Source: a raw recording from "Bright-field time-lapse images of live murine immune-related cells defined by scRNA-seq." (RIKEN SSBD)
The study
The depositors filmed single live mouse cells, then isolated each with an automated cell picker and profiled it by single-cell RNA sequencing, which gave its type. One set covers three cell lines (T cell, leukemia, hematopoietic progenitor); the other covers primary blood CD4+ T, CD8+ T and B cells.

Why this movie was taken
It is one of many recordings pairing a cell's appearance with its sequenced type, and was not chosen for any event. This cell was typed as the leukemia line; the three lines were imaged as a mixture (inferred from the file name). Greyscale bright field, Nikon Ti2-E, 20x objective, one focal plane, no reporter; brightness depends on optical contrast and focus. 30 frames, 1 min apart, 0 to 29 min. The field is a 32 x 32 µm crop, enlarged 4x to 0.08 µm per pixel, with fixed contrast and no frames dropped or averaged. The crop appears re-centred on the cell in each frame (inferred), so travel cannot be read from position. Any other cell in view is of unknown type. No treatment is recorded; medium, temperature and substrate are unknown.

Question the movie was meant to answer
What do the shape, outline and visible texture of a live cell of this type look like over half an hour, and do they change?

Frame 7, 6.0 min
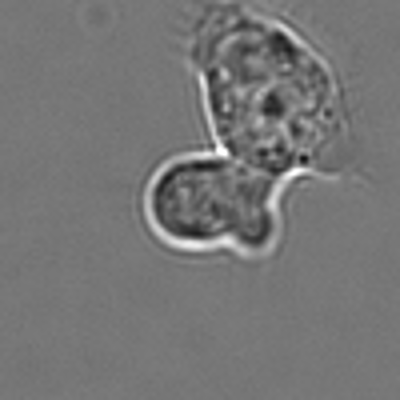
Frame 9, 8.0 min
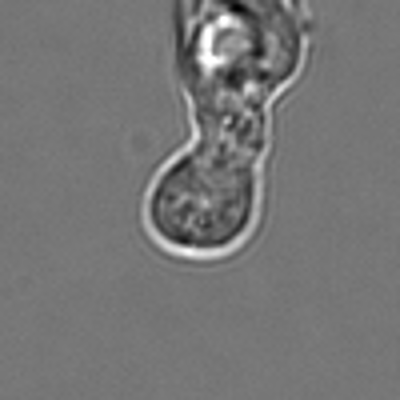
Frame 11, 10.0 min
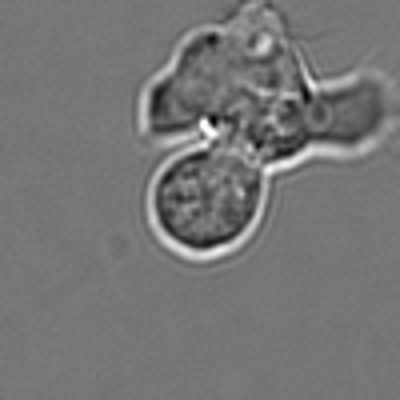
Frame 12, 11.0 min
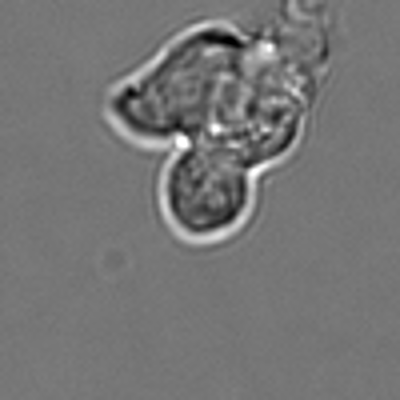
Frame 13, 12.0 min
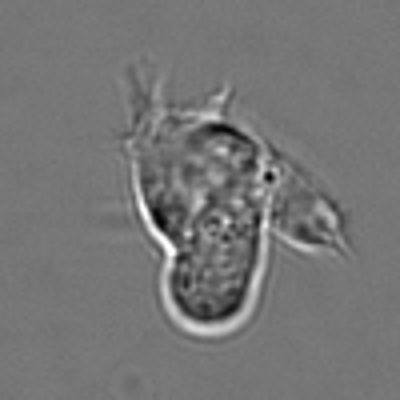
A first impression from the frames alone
A sharp border crosses the neck repeatedly and then vanishes, often when the rear has run into the body. Seen: a line, arc or bright border crosses the neck at 6, 19, 23-24 and 29 min. Each earlier one is gone in the next resolved frame or two, and granules again run through the neck. The 23 min border is convex toward the lobe, as if the body were pushed into it. The notes measure a fast rear around these times (about 10 µm to 19 min, 14 µm over 22-24 min, 8 µm to 29 min), whereas at 20 and 26 min the rear is slow, the neck is long and no border is seen. Inference: the border may be a fold or overlap made when the rear rams the body, rather than a ring that drives the rear. The fit is imperfect, because fast minutes ending at 17, 25 and 27 min lack a full border. A contractile ring, a nucleus at the neck or two pressed cells remain possible. Two cells would also make the paired RNA profile a doublet.

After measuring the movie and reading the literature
Brief lines across a moving leukemia cell's neck
In one crawling mouse leukemia cell, a line briefly crossed the neck between body and rounded rear in 5 of 22 scored frames, each time after a minute of fast rear movement; it is probably a passing fold or an optical overlap, but its cause was not tested.

The tests that would say what this line is, a membrane or myosin label, a nuclear stain, a focus series or faster filming, cannot be run on this movie. Two that could be run, for ramming and for swept side flaps, came out against those versions of a fold.

The cell crawls with a broad granular body and a smooth rounded rear joined by a neck. By eye, a line crosses the neck in 5 of 24 straightened frames, in 4 episodes. They do not look alike: cusp and faint line at 6 min, dark line at 19, bright arc at 23, faint line at 24, bright slab at 29. Three are clear. All three episodes with later frames vanish within one or two frames. An automated detector missed the clearest arc, so scoring is by eye and not blind.

Although the crop follows the cell, faint fixed background allows travel to be recovered; 22 of 28 closure tests agreed, and a background mosaic replaced the last, false step. In the 22 frames with a measured step, borders follow 5 of 10 fast minutes and 0 of 12 slow ones (mean 8.2 against 4.7 µm, p 0.011; 0.067 with a weak arc at 13 min added). Speed just before or after that step does not differ. This is a post hoc result from four episodes in one cell, and half of the fast minutes left no border.

The rear does not clearly ram the body. Neck distance is not significantly shorter at borders, and from 20 to 23 min the rear moved about 20 µm while gaining only 2.4 µm on the neck. Nor is side material raised beforehand; in the border frames it is lower. The neck is not significantly narrower either, and it travels with the cell, which argues against a ring fixed to the dish but not against a thin moving one.

A passing fold or overlap of one continuous cell remains my best reading, at about even odds. The single focal plane can by itself project an overhanging body edge across the neck, with no fold at all. The fourfold enlargement and fixed contrast cannot create a border that comes and goes; frames are neither averaged nor repeated. Re-centring and cropping hide the front and one lobe frame, and one-minute sampling hides whether speed or line comes first.

None of five other movies repeats it; one of three other leukemia cells shows a single comparable waist. The record has no paper. The nearest paper opened describes side bumps moving to the rear in Dictyostelium (PMC3212573). What remains new is a timing hint in one cell.

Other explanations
(a) Optical overhang or focus effect with no fold: 25%. For: five different appearances, a bright slab at 29 min, focus-tiered knobs in plate2_3, single focal plane. Against: outline notches beside some borders; association with speed (though a thicker, rounder cell after a fast step would also give it).
(b) Contractile ring or constriction: 15%. For: fast rear in the same minute. Against: outer neck width not significantly narrower (9.1 vs 9.3 µm incl. halo, p 0.26); narrow necks at 20-21 min (8.1-8.2) have no border; a ring fixed to the dish does not fit, since the neck advances 6-10 µm with the lobe. Halo hides a thin moving ring; no myosin reporter.
(c) Nucleus edge at the neck: 7%. For: round body edge at 19, convex edge at 23. Against: no nucleus identifiable, appearance changes in 1-2 min.
(d) Two pressed cells: 3%. Against: side bulge merges with the lobe, granules run through the neck at 7 and 12 min, halves never part in 29 min. Doublet score unavailable, so not excluded.

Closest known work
PMC3212573 (Van Haastert 2011, passages opened), nearest: Dictyostelium pseudopods become side bumps that end up at the rear; in tail-attached or swimming cells they travel back at about 13 µm/min, arriving in about 1 min. Same: side protrusions reaching the rear within a minute. Differs: organism; no line across a neck or link to rear speed in passages read; my side-material test does not support this route for the borders.
PMC9763939 (passages opened): B-leukemia line with pronounced uropods; no neck border in passages read.
PMC7349263 (opened): leukemia motility; no match for uropod, bleb, neck or constrict.
PMC7028084 (passages opened): T-cell blebbing and uropods; no neck border in passages read.
Abstract only: PMC5636814, PMC4328143, PMC11068741.
Left as new: only the timing of short-lived neck lines after fast rear steps, 5 frames in one cell. Older lymphocyte constriction-ring work is remembered, not tested.

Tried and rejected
Automated curved-line detector: failed its positive control. Mask-based lobe width: includes halo and side bulges, so no volume claim. Pairwise shift for 28-29 min: false match, replaced by mosaic. Tests against my own reading: neck distance, its change, neck width and side material, none supporting ramming or swept flaps. The side-area measure misses flaps lying above or below the neck and is cut at crop edges.

